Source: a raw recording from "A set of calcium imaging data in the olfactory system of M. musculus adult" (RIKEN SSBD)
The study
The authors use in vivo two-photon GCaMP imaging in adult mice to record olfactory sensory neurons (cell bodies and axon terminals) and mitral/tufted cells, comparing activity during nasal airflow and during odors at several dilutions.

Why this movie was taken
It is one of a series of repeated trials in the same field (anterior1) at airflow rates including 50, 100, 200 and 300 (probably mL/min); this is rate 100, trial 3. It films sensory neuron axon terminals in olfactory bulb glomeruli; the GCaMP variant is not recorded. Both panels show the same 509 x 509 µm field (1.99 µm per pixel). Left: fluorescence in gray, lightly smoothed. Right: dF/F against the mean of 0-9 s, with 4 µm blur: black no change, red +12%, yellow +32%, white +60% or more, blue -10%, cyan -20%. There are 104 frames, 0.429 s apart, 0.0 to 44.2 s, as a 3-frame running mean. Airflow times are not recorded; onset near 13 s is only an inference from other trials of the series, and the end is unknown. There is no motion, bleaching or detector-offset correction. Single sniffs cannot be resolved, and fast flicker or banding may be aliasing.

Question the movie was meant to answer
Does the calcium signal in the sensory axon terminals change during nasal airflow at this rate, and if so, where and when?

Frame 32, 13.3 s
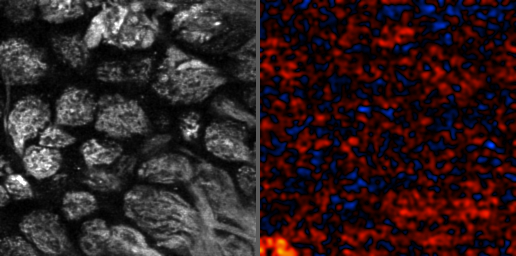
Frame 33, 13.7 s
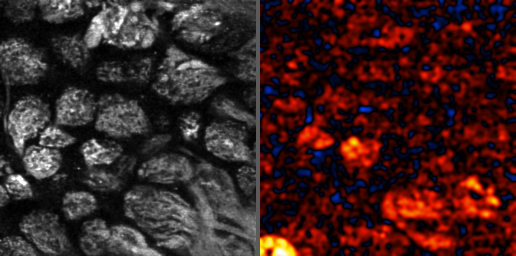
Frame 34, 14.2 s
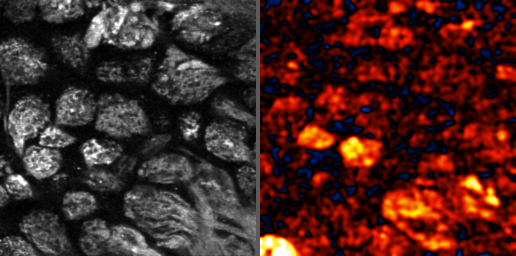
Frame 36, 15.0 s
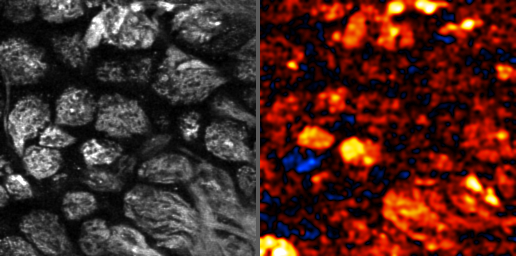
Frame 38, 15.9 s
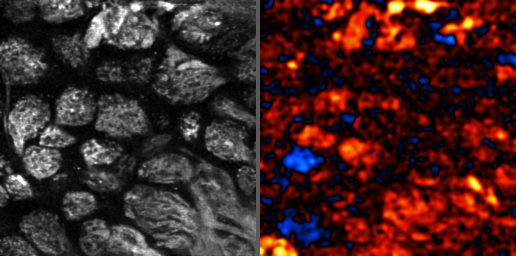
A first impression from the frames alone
Excitation followed by a deep deficit in small groups of terminals that already fluctuated before the stimulus. Frames: both groups gain calcium at onset, cross below baseline near 18 s, sink to about 17-19% below near 23-26 s, and mostly recover by about 29-32 s. Both also wandered visibly before the onset (near 4-7 s). Inference: spontaneously active axons may be driven, adapt, and then fire less than at rest; the pre-stimulus fluctuation supports high ongoing activity. Their compact size within larger structures suggests axon subgroups or very small glomeruli. This biphasic form differs from the pure suppression elsewhere, so two mechanisms may coexist.

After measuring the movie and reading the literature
Airflow excites, then quiets, two nerve-ending patches
When air starts flowing through a mouse's nose, two small patches of smell-nerve endings in the brain brighten for about two seconds and then fall clearly below their resting brightness for about ten seconds, in all five recordings checked at the two lower flow rates and only weakly in the one at a higher rate.

In this field, nasal airflow makes two compact patches of sensory axon terminals brighten, fall below rest, then recover. Patch A is the bright core of the right-hand glomerulus (about 24 um across); patch B lies below the large striated glomerulus (about 33 um). Both phases appear in 5 of 5 movies at rates 50 and 100: A +10 to +29% then -11 to -28%, B +19 to +30% then -17 to -24%. The single rate-200 movie is weak during the same window (A -4%, B -8%). Zero is crossed at about 16-18 s, earlier than the reader said in the main movie, and recovery at 50/100 comes at 27-33 s.

Patches drawn in two movies and measured in the others behave alike, and 1 of 566 random discs elsewhere does the same. Local drift is at most 0.1 pixel and almost nothing clips. The running mean and smoothing can blur but not create a ten-second deficit. The strongest responders do not undershoot.

The cause is unresolved. The reader proposed active axons that are driven, adapt and then fire below rest. I compared that with two opposing airflow effects added together, fitting rate-100 movies and predicting the others. Neither won: adaptation predicted rate 50 better, addition predicted rate 200 better, and most predictions were poor. At rate 50 the purely suppressed glomerulus recovers well before A and B, against addition. At 200, longer excitation goes with less deficit, against adaptation.

Pre-stimulus fluctuation gives limited help. A fluctuates more than any of 205 matched discs, but B does so only in some movies, and its deficit is as deep when it was quiet. Across the field, earlier variability predicts later deficit only weakly (rho about -0.2), while stronger excitation goes with less deficit (rho +0.53).

Space also differs between patches. In A, only the deficit is clearly local; its fractional excitation is no larger on average than the ring's, so mixing of unresolved or out-of-focus terminals could supply part of it. In B the absolute rise is 3 to 8 times the ring's in 6 of 6 movies, so in-plane spill is not enough, and the phases coincide. Whether single axons carry both phases cannot be told at 2 um pixels. Firing was not measured, flow times are inferred, and there is no no-flow control.

The record has no text, and the probable source, Iwata et al. 2017, could not be opened. The nearest paper opened, PMC13116878, ties resting glomerular calcium to sensory spiking and airflow but shows no such time course. What is left as new is a repeatable biphasic airflow response in two patches of one field: a new case of a known kind.

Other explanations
1. Adaptation of spontaneously active axons after excitation (the reader's view), about 35%. For: it predicts rate 50 better and fits B at rate 100 slightly better; both patches are brighter than their surround (A ~100 vs 60, B ~76 vs 38); A fluctuates more than matched discs; in B the two phases coincide; baseline variance predicts deficit in other trials in the expected direction (blockwise brightness-adjusted rho -0.20, -0.18; at 50 -0.14 with interval including zero; at 200 -0.24). Against: it fails at 200, where longer excitation gives less deficit; B's deficit is as deep in quiet trials 1 and 4; field-wide, more excitation goes with less deficit (rho +0.53).

2. Presynaptic inhibition by bulb interneurons, about 12%. Local and slow, but not shared by the rest of A's glomerulus. Untested.

3. Optical mixing or averaging of an excited surround with a suppressed spot, about 8% as a full account. The 3-frame mean and smoothing blur but cannot create a 10-s deficit. In B the absolute rise is 3 to 8 times the ring's in 6 of 6 movies, so in-plane spill is not enough. In A it is 1.2 to 2.4 times the ring's, and fractionally no different on average, so a share from overlapping, out-of-focus or unresolved terminals stays possible.

4. Focus, motion or vascular artefact, about 3%. Drift and sharpness argue against; small z tilt cannot be excluded. Red/blue doublets at the top of the field look displaced and were excluded.

5. Indicator undershoot, about 2%: strongest responders show none.

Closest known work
Nearest opened: PMC13116878 (passages): basal glomerular calcium depends partly on sensory neuron spiking and nasal airflow, and allows graded decreases as well as increases. Same: resting activity that can be lowered. Differs: whole glomeruli, Twitch-2B in awake mice, no excitation-then-deficit time course. Left as new: the repeatable biphasic form in two patches.

PMC8270923 (passages): presynaptic calcium within single Xenopus glomeruli is largely homogeneous, but stimulus trains induce distinct patterns. Same: sub-glomerular differences. Differs: tadpole, odour, no airflow deficit.

PMC7335155 (passages): OMP-GCaMP3 axon terminals in mice; inhibitory responses more easily seen in glomeruli than in cell bodies; GABA-B/D2 suppression of terminals. Differs: odours, no biphasic airflow response in passages read.

PMC6597857 (passages): clean-air inhalation suppresses some superficial tufted cells. Differs: output cells.

PMC4585128 (passages): habituation after a 30-s odour attributed to peripheral adaptation. Differs: smaller later responses, not a fall below rest.

PMC7378796 (passages): sensory input locks to sniffing. Differs: no slow deficit in passages read.

PMC9354957 (passages): variable spontaneous activity of sensory neurons; cites Iwata 2017 and Inagaki 2020 (widespread inhibition in mouse sensory neurons in vivo), neither opened.

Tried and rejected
The additive model was first put at 60%; the cross-rate prediction test split between models, so it was lowered to 40%. An earlier wording, 'all six recordings', was narrowed: at 200 A is only -4%.

First cross-trial maps added a constant to the denominator and made dim gaps look suppressed; maps, biphasic list and correlations were redone and the a check 'pure suppression' list is not used. Pixelwise variance-deficit rho of -0.24 to -0.32 in a check was largely brightness and offset; adjusted it is -0.10 to -0.16, or -0.25 and -0.31 among 118 suppressed pixels.

A third biphasic area, lower-left glomerulus (x~54 y~247), lies near a very bright edge responder and is not claimed. Top-of-field spots were rejected: their sign changes between trials, as displacement would give.

